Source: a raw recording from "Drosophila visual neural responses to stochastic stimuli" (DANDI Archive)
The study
The authors alter ion channel expression in single cell types of the fly's motion-detection circuit, and ask how the timing of excitatory and inhibitory inputs sets the speed tuning of motion detection. T4 cells (light edges) receive excitation from Mi1 and Tm3 and inhibition from Mi4 and CT1.

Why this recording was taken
It is one of many, in control and manipulated flies, made to measure the responses of single cell types to visual stimuli. This is a living female control fly (Mi4_GC6f, no manipulation listed). Mi4 neurons in the optic lobe express GCaMP6f (brighter when calcium rises); two-photon, 930 nm excitation. One grey panel, fixed contrast, 1 px smoothing, enlarged 2x. Four raw frames are averaged per movie frame, about 0.31 s apart, 195 frames over about 60 s, from late in the session; times assume 13 Hz (a series header says 3 Hz, taken as an error). Averaging hides faster changes. The stimulus during this clip is not stored. Frames appear already motion-corrected (possible black margins, jumps); bleaching is uncorrected. Stripes or uniform flicker are probably stray stimulus light. Scale not recorded. The clip was not chosen for its content and may be uneventful.

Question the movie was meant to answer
Does calcium in Mi4 neurons change during the session, and if so where, when and how fast?

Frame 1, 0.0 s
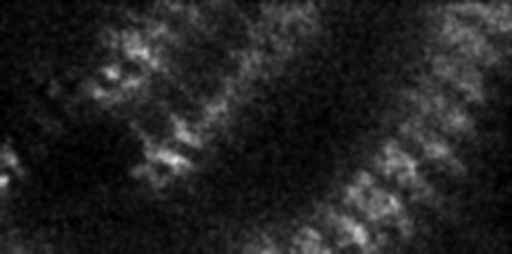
Mi4 neurons are columnar, roughly one per medulla column, so the population tiles visual space retinotopically. From other work, each Mi4 sends a neurite through the medulla, with arbors in the distal layers and again around M8 to M10, where it contacts T4 dendrites. Mi4 is GABAergic and gives sustained responses to light increments. Its slow inhibition reaches the base of each T4 dendrite, on the same side as CT1 and C3 and opposite Mi9 [PMC5435463, PMC7069908], while Mi1 and Tm3 supply faster excitation in the middle; the relative timing of these inputs shapes T4's direction and speed tuning. Here GCaMP6f reports Mi4 calcium in an unmanipulated control, so any change would describe normal Mi4 dynamics.

The Mi4 arbors form separate bands with dark neuropil between them, where few labelled processes lie in the plane. The broad band breaks into repeated clumps, as expected for neighbouring columns; a thinner band and a nearby cluster are probably arbors in another layer, though I cannot assign layers with confidence. Some terminals already shine, notably at the near end of the thin band and in the cluster, while the enlarged stretch of the broad band is dimmer and diffuse. One frame cannot separate higher calcium from denser expression or better focus, so this is only the reference for later changes.

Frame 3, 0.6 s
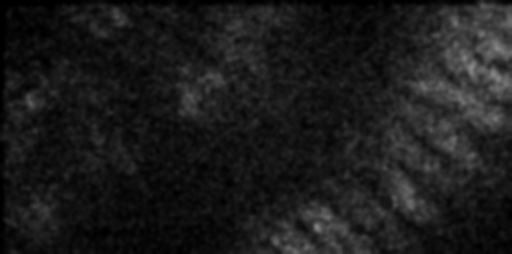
The fly's brain has most likely shifted under the focal plane, so the plane now cuts different parts of the Mi4 arbors; this is not good evidence that their calcium fell. By 0.3 s the cluster's separate spots have given way to an arc, and the brightest terminal of the thin band has become faint strands while its neighbour stays bright. By 0.6 s both groups are nearly gone, leaving only weak patches, whereas the broad band persists as slanted, elongated columnar units separated by darker gaps.

A calcium drop should dim the same arbors in place; it would not redraw their outlines. The dark margin along two edges also fits a large alignment shift. GCaMP6f can fade appreciably within a few hundred milliseconds, so some real decline could be hidden here, but it cannot be separated out. Movement of the fly, such as muscle or gut contractions, is a plausible cause, though none is visible. Whether the original arbors return will test this.

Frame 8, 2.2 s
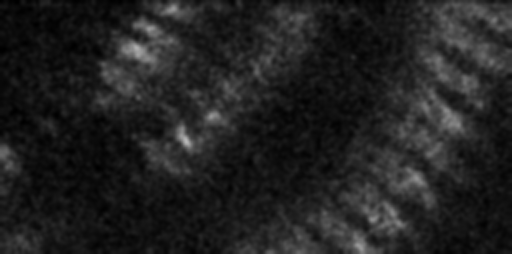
The focal plane probably keeps moving through the Mi4 arbors, so this recovery is better read as labelled processes coming back into view than as a calcium rise. Bright terminals reappear in the lost cluster and at the end of the thin band by 0.9 to 1.2 s, but their outlines are redrawn from frame to frame. By 2.2 s the cluster is a row of repeated units and the thin band a longer strip, neither matching its earlier form. The broad band's units also change shape, and its brightest stretch fades after 1.5 s as the other bands fill in. Such opposite changes fit a shifting plane, though real calcium changes could be mixed in.

The new view helps the anatomy: three roughly parallel bands, two clearly periodic, support the cluster being another arbor layer. A faint strand between the cluster and thin band around 1.2 to 1.5 s may be a connecting Mi4 neurite. No calcium response can yet be assigned to a column.

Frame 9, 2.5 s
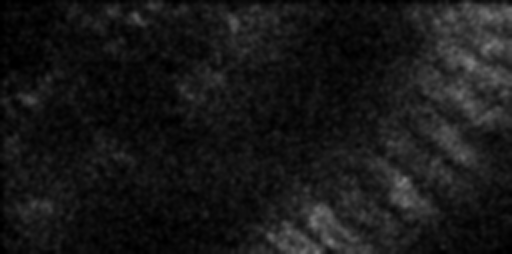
The Mi4 arbors in the cluster and thin band have slipped out of the focal plane again, most likely because the brain moved, not because their calcium fell. Within a single 0.3 s step both groups drop almost to background, including the two sharp terminals at the end of the thin band. Only weak patches remain, some at places that held no clear arbor before. The broad band stays visible, but its columnar units are redrawn as slanted strips with different ones brightest.

A real fall in calcium would probably leave the same arbors faintly outlined by resting GCaMP6f. If the three bands are layers of the same Mi4 population, a shared shutdown should also have dimmed the broad band more uniformly, although calcium can differ between compartments.

The view resembles the one at 0.6 s, so the tissue probably moves back and forth instead of drifting steadily. Two losses do not establish a rhythm, and a smaller calcium change could still be hidden.

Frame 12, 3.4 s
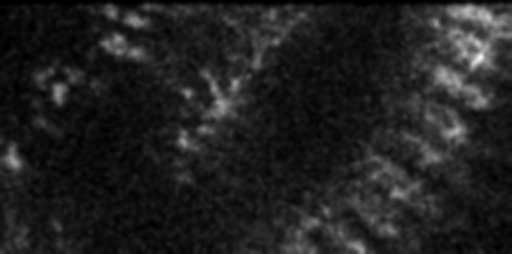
The Mi4 arbors are moving back into the focal plane, and the tissue seems to be slowing. The cluster returns first: faint terminals at 2.8 s become a three-lobed terminal and neighbouring paired boutons by 3.1 s, and these largely keep their outlines at 3.4 s. The thin band lags, resolving only at 3.4 s into a forked neurite with small swellings, probably fine branches of Mi4 arbors. A plane sweeping through tilted layers could produce this order, since finer structure appears as well as more light. This second return supports back-and-forth movement, though not a regular rhythm.

In the broad band, diffuse strips sharpen into columnar clumps, some with dim centres, perhaps where unlabelled processes fill the column's core. One clump brightens in nearly the same place from 3.1 to 3.4 s, while the three-lobed terminal dims slightly. Local calcium changes could contribute, but the thin band is still being redrawn, so focus remains the simpler explanation.

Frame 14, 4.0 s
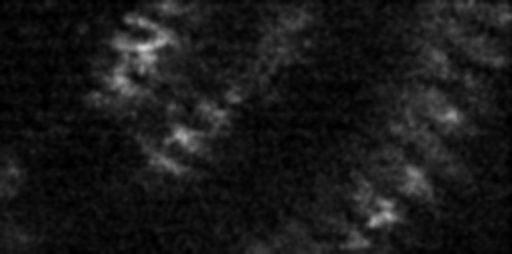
The Mi4 arbors are still moving through the focal plane, so my suggestion at 3.4 s that the tissue was slowing was premature. By 3.7 s the three-lobed terminal is almost gone, the paired boutons have merged into slanted strips, and the thin band's forked neurite has become diffuse patches; motion within the averaged frames could add to that softness.

By 4.0 s the cluster has become a looped process joined to a chain of swellings, while the near end of the thin band shows a few separate, repeated arbors. Their spacing suggests neighbouring columns, which strengthens the case that this band is also a columnar Mi4 layer. The loop may be terminal branches curving around an unlabelled column core.

The broad band meanwhile dims along most of its length, leaving a few bright clumps. Calcium could rise in one layer and fall in another, but shapes change in all three, so a shifted or tilted plane explains this better. No calcium response can be isolated.

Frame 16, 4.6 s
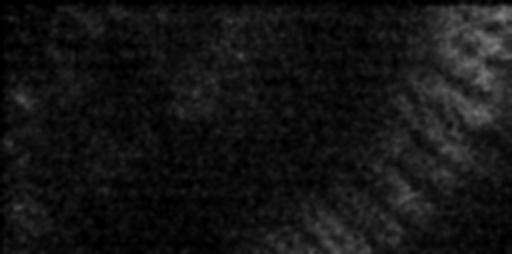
The Mi4 arbors of the cluster and thin band have left the focal plane for a third time, which makes recurring tissue movement more convincing than a calcium shutdown. The loss takes two steps: at 4.3 s the looped process is reduced to a dim, redrawn remnant and one thin-band arbor persists in altered form; by 4.6 s only faint haze is left. The losses at about 0.6, 2.5 and 4.6 s are roughly 2 s apart, so a slow rhythm is now plausible, perhaps from repeated muscle or gut contractions, though three events cannot prove it.

The broad band again changes from compact clumps to slanted columnar strips with dark gaps, much as at 0.6 s, and the dark margin returns, so the tissue seems to revisit a similar position. The band's far end brightens while its near clumps fade. A visual stimulus could drive Mi4 calcium periodically too, but would not replace the arbors' outlines. Comparing only frames from matching positions would be the fairer test for calcium.

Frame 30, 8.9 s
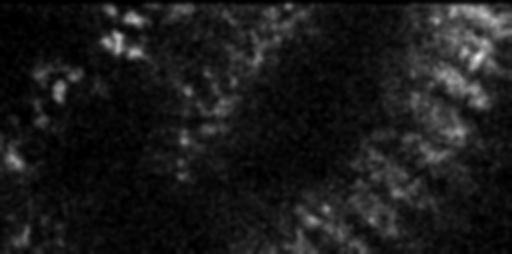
The same Mi4 arbors now return repeatedly, the best evidence so far that the brain moves back and forth through the focal plane. At 5.2, 6.8 and 8.9 s the cluster shows the same group of compact terminals beside the same partly ring-shaped arbor, and the broad band shows the same slanted columnar unit. Between these views, at 6.2, 7.4 and 8.3 s, the arbors blur or take other forms; 8.3 s partly resembles the view at 4.9 s, just after the last loss. Returns about 1.6 and 2.1 s apart suggest a loose rhythm, perhaps from muscle or gut contractions.

These matched views allow a fairer calcium comparison. The cluster terminals and the slanted unit return at broadly similar brightness, somewhat higher at 8.9 s, so they show no large lasting calcium change. The thin band matches less well, going from one clump to fine strands to a beaded network, so depth still differs slightly. That could explain the modest brightening, though a small calcium rise remains possible.

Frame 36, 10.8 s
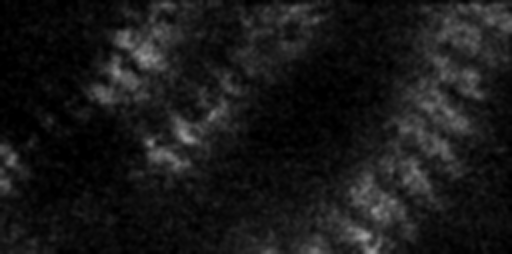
The Mi4 arbors hold nearly still from 8.9 to 10.5 s, and their calcium shows no large sustained change over this window, the longest fair comparison so far. The same cluster terminals, partly ring-shaped arbor and slanted columnar unit persist, with modest brightness changes. The slanted unit's tip and the thin band peak around 9.2 to 9.5 s and then ease. A small, brief calcium rise could contribute, but outlines also shift at 9.5 s, so slight defocus is at least as likely. Steady calcium could mean an unchanging stimulus, or one that does not drive these columns.

The thin band now resolves into a continuous beaded layer, probably fine Mi4 branches with varicosities. A faint strand recurs between it and the cluster, strengthening the case for a connecting neurite.

At 10.8 s the tissue jumps within one step: all three bands are redrawn, and the broad band's far end dims while its near end brightens. This pause weakens my suggested 2 s rhythm; irregular movements interrupting a resting position fit better.

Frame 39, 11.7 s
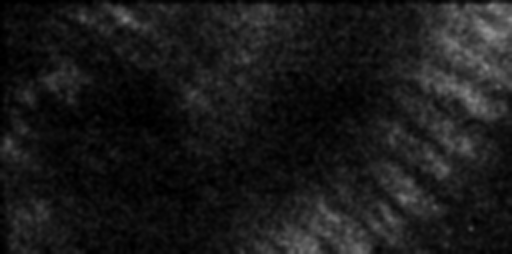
The Mi4 arbors briefly come into sharp focus, then leave the plane again, so this is better explained by another tissue movement than by a calcium rise and collapse. At 11.1 s the cluster becomes a partial ring with bright swellings, one thin-band arbor brightens, and a broad-band clump resolves into a ring around a dim core. Fine detail sharpens along with the light, which favours focus, although a brief calcium rise could contribute.

That view also gives the clearest sign yet of thin strands running from the cluster toward individual thin-band arbors. They are probably Mi4 neurites linking two layers within a column, though continuity within one cell is not proven.

By 11.4 s both groups are almost gone, with faint patches in new places. By 11.7 s the broad band is a regular series of slanted columnar strips, brightest at its far end, and the dark margin has returned. This closely resembles 0.9 and 8.3 s, each reached just after an earlier displacement, so the tissue probably revisits the same stages of one movement.

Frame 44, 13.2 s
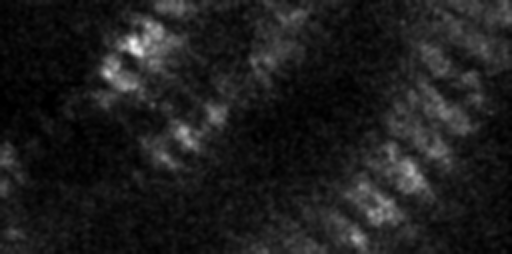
The Mi4 arbors return to the focal plane after the 11.7 s displacement and then pass into another view, so tissue movement still explains more than calcium does. By 12.0 s the cluster shows compact terminals, one with a dim core, beside a partly ring-shaped arbor, much like the resting view at 8.9 s. From 12.3 to 12.6 s the paired boutons nearly hold their outlines and brightness, arguing against a large calcium change there, while the thin band tightens from scattered varicosities into a beaded layer.

At 12.9 s all three bands soften. By 13.2 s the cluster is a bright partial ring, the thin band has three evenly spaced arbors, probably neighbouring columns, and the broad band's near clumps outshine its far end. This resembles 4.0 and 11.1 s, both of which preceded a loss, so the brain may retrace a similar path during each movement. A calcium rise in the ring remains possible, but its outline was redrawn as it brightened.

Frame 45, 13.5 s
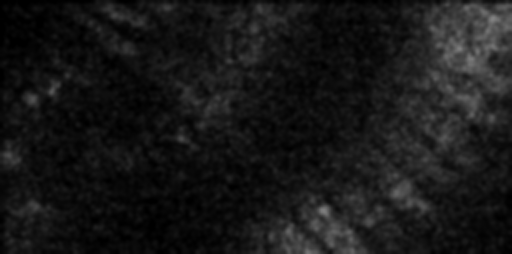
The Mi4 arbors of the cluster and thin band have left the focal plane again, and the tissue retracing a familiar path explains this better than a calcium collapse. The bright partial ring and the three thin-band arbors vanish within one 0.3 s step, with no dim copy left in place; only faint slanted strips and a few small spots appear, mostly where no clear arbor lay before. GCaMP6f could lose much of its signal in that time, but it would not redraw the arbors.

The loss fits the pattern noted at 13.2 s: a partial-ring view has now preceded a loss three times. It also comes about 2 s after the loss at 11.4 s, so the roughly 2 s rhythm may return in bouts between pauses.

The broad band's near clumps fade or shift while its far end becomes a bright, grainy haze without clear columns. Another part of the layer has probably entered the plane, though a local calcium rise there cannot be excluded.

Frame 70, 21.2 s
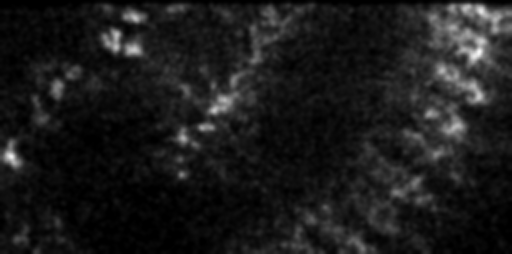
The large brain movement that has carried the Mi4 arbors out of the plane now stops. Two further losses come at about 16.0 and 18.5 s, each after the usual resting view and a short passage through altered arbors. The resting view then returns at 19.4 s and holds to 21.2 s, longer than at any time before. Each excursion runs through its views in much the same order and lasts about two seconds, apart from occasional pauses, so one repeated, one-way cycle fits better than random shifts. Rhythmic muscle or gut contractions that have ended are a plausible cause, though none is visible.

Matched resting views show no clear calcium response. The arbors at 14.8 and 20.0 s match well, as do those at 17.2 and 21.2 s. In both pairs the cluster terminals and thin band are brighter later, while the slanted unit's tip changes little. A modest calcium rise in some arbors is possible, but finer detail at 21.2 s, including a divided terminal and separate varicosities, suggests that sharper focus contributes.

One neighbouring broad-band arbor goes from a filled clump to a hollow ring by 20.0 s, then a broken clump at 21.2 s. The plane is probably cutting its branches at different depths around an unlabelled column core, so even resting views are not identical.

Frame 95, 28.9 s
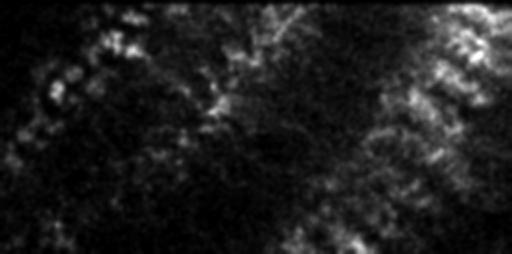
Mi4 now shows its best candidate calcium change so far: a rapid rise shared by all three bands, with many arbors keeping their outlines. The arbors weaken unevenly after 21.2 s and most are low at 25.2 to 25.5 s. Then within about 0.7 s, by 26.2 s, the broad band brightens by about half, much of it beyond its starting level, and it stays high to 28.3 s before easing. A step in visual drive to these columns could produce this.

From 23.7 to 25.2 s the dark neuropil carries a haze, roughly twice its usual level, which is gone by 25.8 s, just as the rise begins. If it is stray stimulus light, the stimulus changed then, but whether Mi4 answered the end of the bright screen or the next stimulus is unknown. While the haze lasts, the near end of the broad band fades but one neighbouring arbor stays clear, so columns may be driven differently.

Focus still contributes. A single terminal beyond the cluster fades without recovering, giving way to a chain of small boutons, and one slanted broad-band arbor gains a bright tip absent at 21.2 s.

From 26.5 s the strand between cluster and thin band is clearer and persists, supporting a connecting Mi4 neurite.

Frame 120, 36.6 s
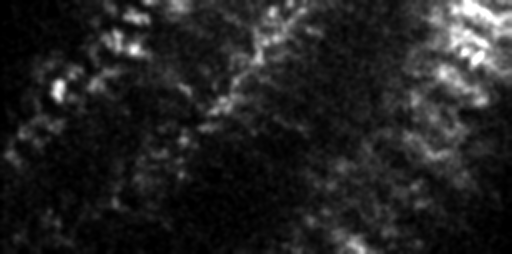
Mi4 dims and recovers twice in this interval while most arbors stay in view, which strengthens the case for shared calcium changes lasting seconds. All three bands are weaker by 30.2 s and stay low until 32.6 s. They rise within about half a second, the broad band by roughly 40 per cent, to a plateau at 33.2 to 33.8 s, slip back together by 35.1 to 35.7 s, and rise again at 36.3 s. By 36.6 s the brightest broad-band arbors and several cluster terminals exceed their level at 28.9 s, so bleaching cannot explain the pattern. The fast, simultaneous rises and slower falls suggest steps in wide visual drive to these columns, but the stimulus timing is unknown.

Focus still contributes. One slanted broad-band arbor loses its bright tip at 31.4 s, regains it at 34.2 s and loses it again, ending as a patchy, partly hollow outline while its neighbour persists. The thin band also changes from separate clumps to a nearly continuous beaded process, probably Mi4 branches coming into the plane. The strand from the cluster fragments during the dimming, so it did not persist as steadily as I suggested.

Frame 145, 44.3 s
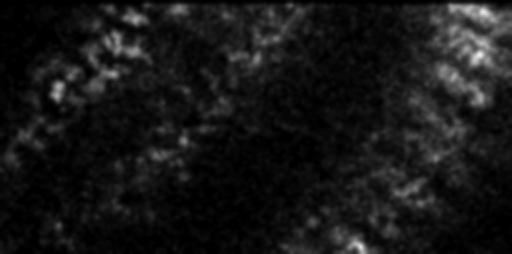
Mi4 gives the clearest calcium response so far: activity sweeps along the broad band from the middle toward the near end in under a second. At 38.8 to 39.1 s mid-band columns brighten as the far end fades and the near end dips; by 39.4 s the next columns toward the near end light up to more than twice their resting level, and by 39.7 s those at the near end follow while the mid-band ones decline. Each column stays up for about 0.5 to 0.9 s and keeps its outline, with no matching shift of the tissue, so calcium explains this better than focus.

The distal arbors join in later: the middle of the thin band peaks at 40.0 to 40.3 s and the cluster's near-end terminals at about 40.6 s. Because Mi4 maps visual space, an edge or bar crossing the eye is the likely cause, reaching each layer's columns in turn, though the stimulus is unknown. The dip just before the near end lights up could be surround inhibition or a dark leading edge.

After this the signal sinks in most arbors until 44.3 s, a third shared dimming. The thin band breaks into scattered patches and the dark margin returns, so tissue movement may contribute; waning visual drive is another possible cause, and bleaching cannot yet be excluded for this fall.

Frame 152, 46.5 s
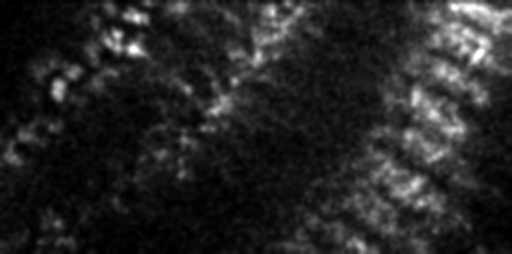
Mi4 now carries a second wave of activity along the broad band, from column to column and in the opposite direction to the one at 39 s. The near end of the band starts to brighten by 45.5 s, its neighbours follow at 45.8 s, mid-band arbors at 46.2 s and the next ones at 46.5 s, while the first arbors already ease. Many reach two to three times their resting signal. A bent arbor visible since 44.3 s brightens strongly in place, and the tissue does not shift with the wave, so calcium explains this better than focus. Several columns dip slightly just before their turn, as they did at 39 s.

The distal arbors now lead instead of lagging: the cluster's near-end terminals peak at about 45.2 s and the middle of the thin band at 45.5 s, roughly opposite the active broad-band arbors, and the activity spreads along the thin band in the same direction. The order between layers reverses with the direction of travel, so the lead probably reflects which columns the plane cuts in each layer, not a signalling delay. Because Mi4 maps visual space and responds to light increments, a bright edge or bar moving across the eye is the likely cause, now moving the other way, though the stimulus is unknown.

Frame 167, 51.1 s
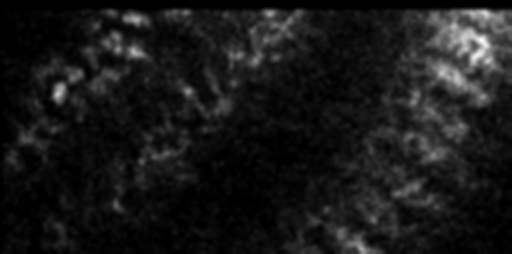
The calcium wave in Mi4 ends quickly. By 47.4 s the mid-band arbors lit at 46.5 s have dimmed sharply but remain as faint copies, including the bent arbor and the lower slanted arbor. That is what a calcium fall should look like, so it strengthens the case for a true response, lasting about a second in each column. Because Mi4 is known to hold its response while light stays on, such brevity suggests a passing bar or brief flash more than a lasting brightness step.

One slanted mid-band arbor brightens again at 48.0 to 48.6 s, mainly at its inner tip, while its neighbour stays weak, then fades by 51.1 s. This could be a second, local response, but its outline also becomes smoother, so focus may contribute. The thin band fades more slowly, and the widening margin shows drift, so its decline is not purely calcium. As it dims, two fine strands converge on one arbor, probably Mi4 branches entering this layer.

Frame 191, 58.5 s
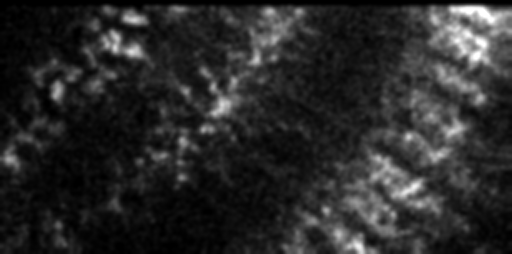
Mi4 neurons stay quiet for about five seconds and then carry a third wave, running along the broad band from the near end toward the middle as at 45.5 to 46.5 s. From 51.1 to 54.8 s the arbors keep their outlines at a low level, a useful resting baseline, before a small shared rise at about 55.4 s. By 57.2 s the far end and the inner part of the bent arbor are brighter, but this is a slow shared increase and not the start of the wave. The near end lights up at 57.8 to 58.2 s and the next columns by 58.5 s, to more than twice their resting signal. The slanted arbor brightens in nearly its 56.0 s shape, so calcium explains this better than focus.

The distal arbors lead again: the cluster's near-end terminals climb from about 57.2 s to roughly three times their resting signal at 58.2 s, and the thin band's middle arbor peaks at 58.2 s, with a beaded chain beyond it. Columns further along the broad band dip at 58.2 s, just before the wave reaches them. Another moving bright feature, travelling the same way as at 46 s, is a likely cause. One cluster terminal dims meanwhile, so not every arbor joins in. This strong recovery also argues against bleaching as the main cause of the decline before 44.3 s.

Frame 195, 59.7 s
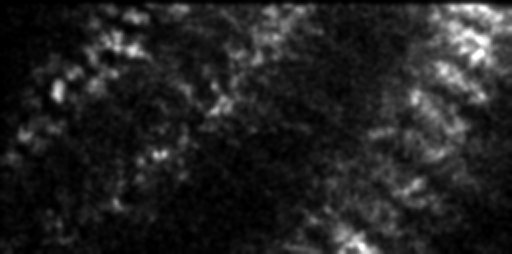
The Mi4 wave carries on along the broad band toward the far end and then dies away. As the lower slanted arbor dims sharply by 58.8 s, the arbors between it and the far end reach their peak, about twice their resting level, then ease through 59.7 s. This is the same order as in the first part of the wave, so one feature moving over the eye fits the whole event, which crosses most of the imaged band in about a second. The arbors keep recognisable outlines, and the fading one leaves a faint copy with one persistent tip, so calcium changes probably dominate, though small shape changes mean focus contributes.

The thin band's middle arbor and beaded chain fade, and the cluster's near-end terminals fall from their peak to near their resting level by 59.7 s, while a small thin-band bouton and one cluster terminal brighten nearly in place. Both ends of the broad band stay fairly bright, so the activity does not end as a general shutdown. Mi4 calcium can therefore change locally within about 0.3 s. Without the stimulus record, what moved across the eye remains a guess.

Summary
Mi4 neurons tile the medulla column by column. From other work, they respond to light increments with sustained activity and deliver slow GABAergic inhibition to the base of T4 dendrites, on the same side as CT1 and opposite Mi9 [PMC5435463, PMC7069908], helping set direction and speed tuning. Here their arbors form three bands, probably layers of one columnar population.

Until 19.4 s, tissue movement dominates. Arbors leave the focal plane near 0.6, 2.5, 4.6, 11.4, 13.5, 16.0 and 18.5 s, passing through much the same views in the same order, often about 2 s apart. Matched resting views show no clear response. The view is then fairly stable. All bands rise together near 26, 33 and 36 s and fall again over seconds. Three waves of activity then cross the broad band: from the middle to the near end at 39.1 to 39.7 s, and from the near end toward the far end at 45.5 to 46.8 s and 57.8 to 58.8 s. Between the last two the arbors are mostly quiet.

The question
Yes. Mi4 calcium very probably changes, most clearly in the three waves: neighbouring broad-band columns brighten in turn to as much as two to three times rest, for about 0.5 to 1 s each, keep their outlines, and show no matching tissue shift. Parts of the thin band and the cluster's near end join in. The shared rises, each within about 0.7 s, are probably calcium too, with focus contributing, most of all near 26 s. Before 19.4 s movement hides smaller changes. Averaging limits timing to about 0.3 s, and without the stimulus record neither the cause nor the true response speed can be established.

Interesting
1. The waves run both ways, and the distal bands lead in the forward waves but lag in the reverse one. This fits a feature moving across a retinotopic map that the plane cuts at different positions in each layer, not a fixed delay between layers. Fairly confident; map receptive fields with known bars.

2. Several columns dim by about 15 to 35 per cent just before the wave reaches them. In another control fly, neighbouring Mi4 columns change in opposite directions for seconds, so an inhibitory surround is plausible; a dark leading edge would also do it. Low to moderate confidence; compare isolated bright and dark bars.

3. The brain movement repeats one sequence of views and stops at 19.4 s. Muscle or gut contractions could drive it. Confident about movement, not its source; film the fly and add a calcium-independent marker.

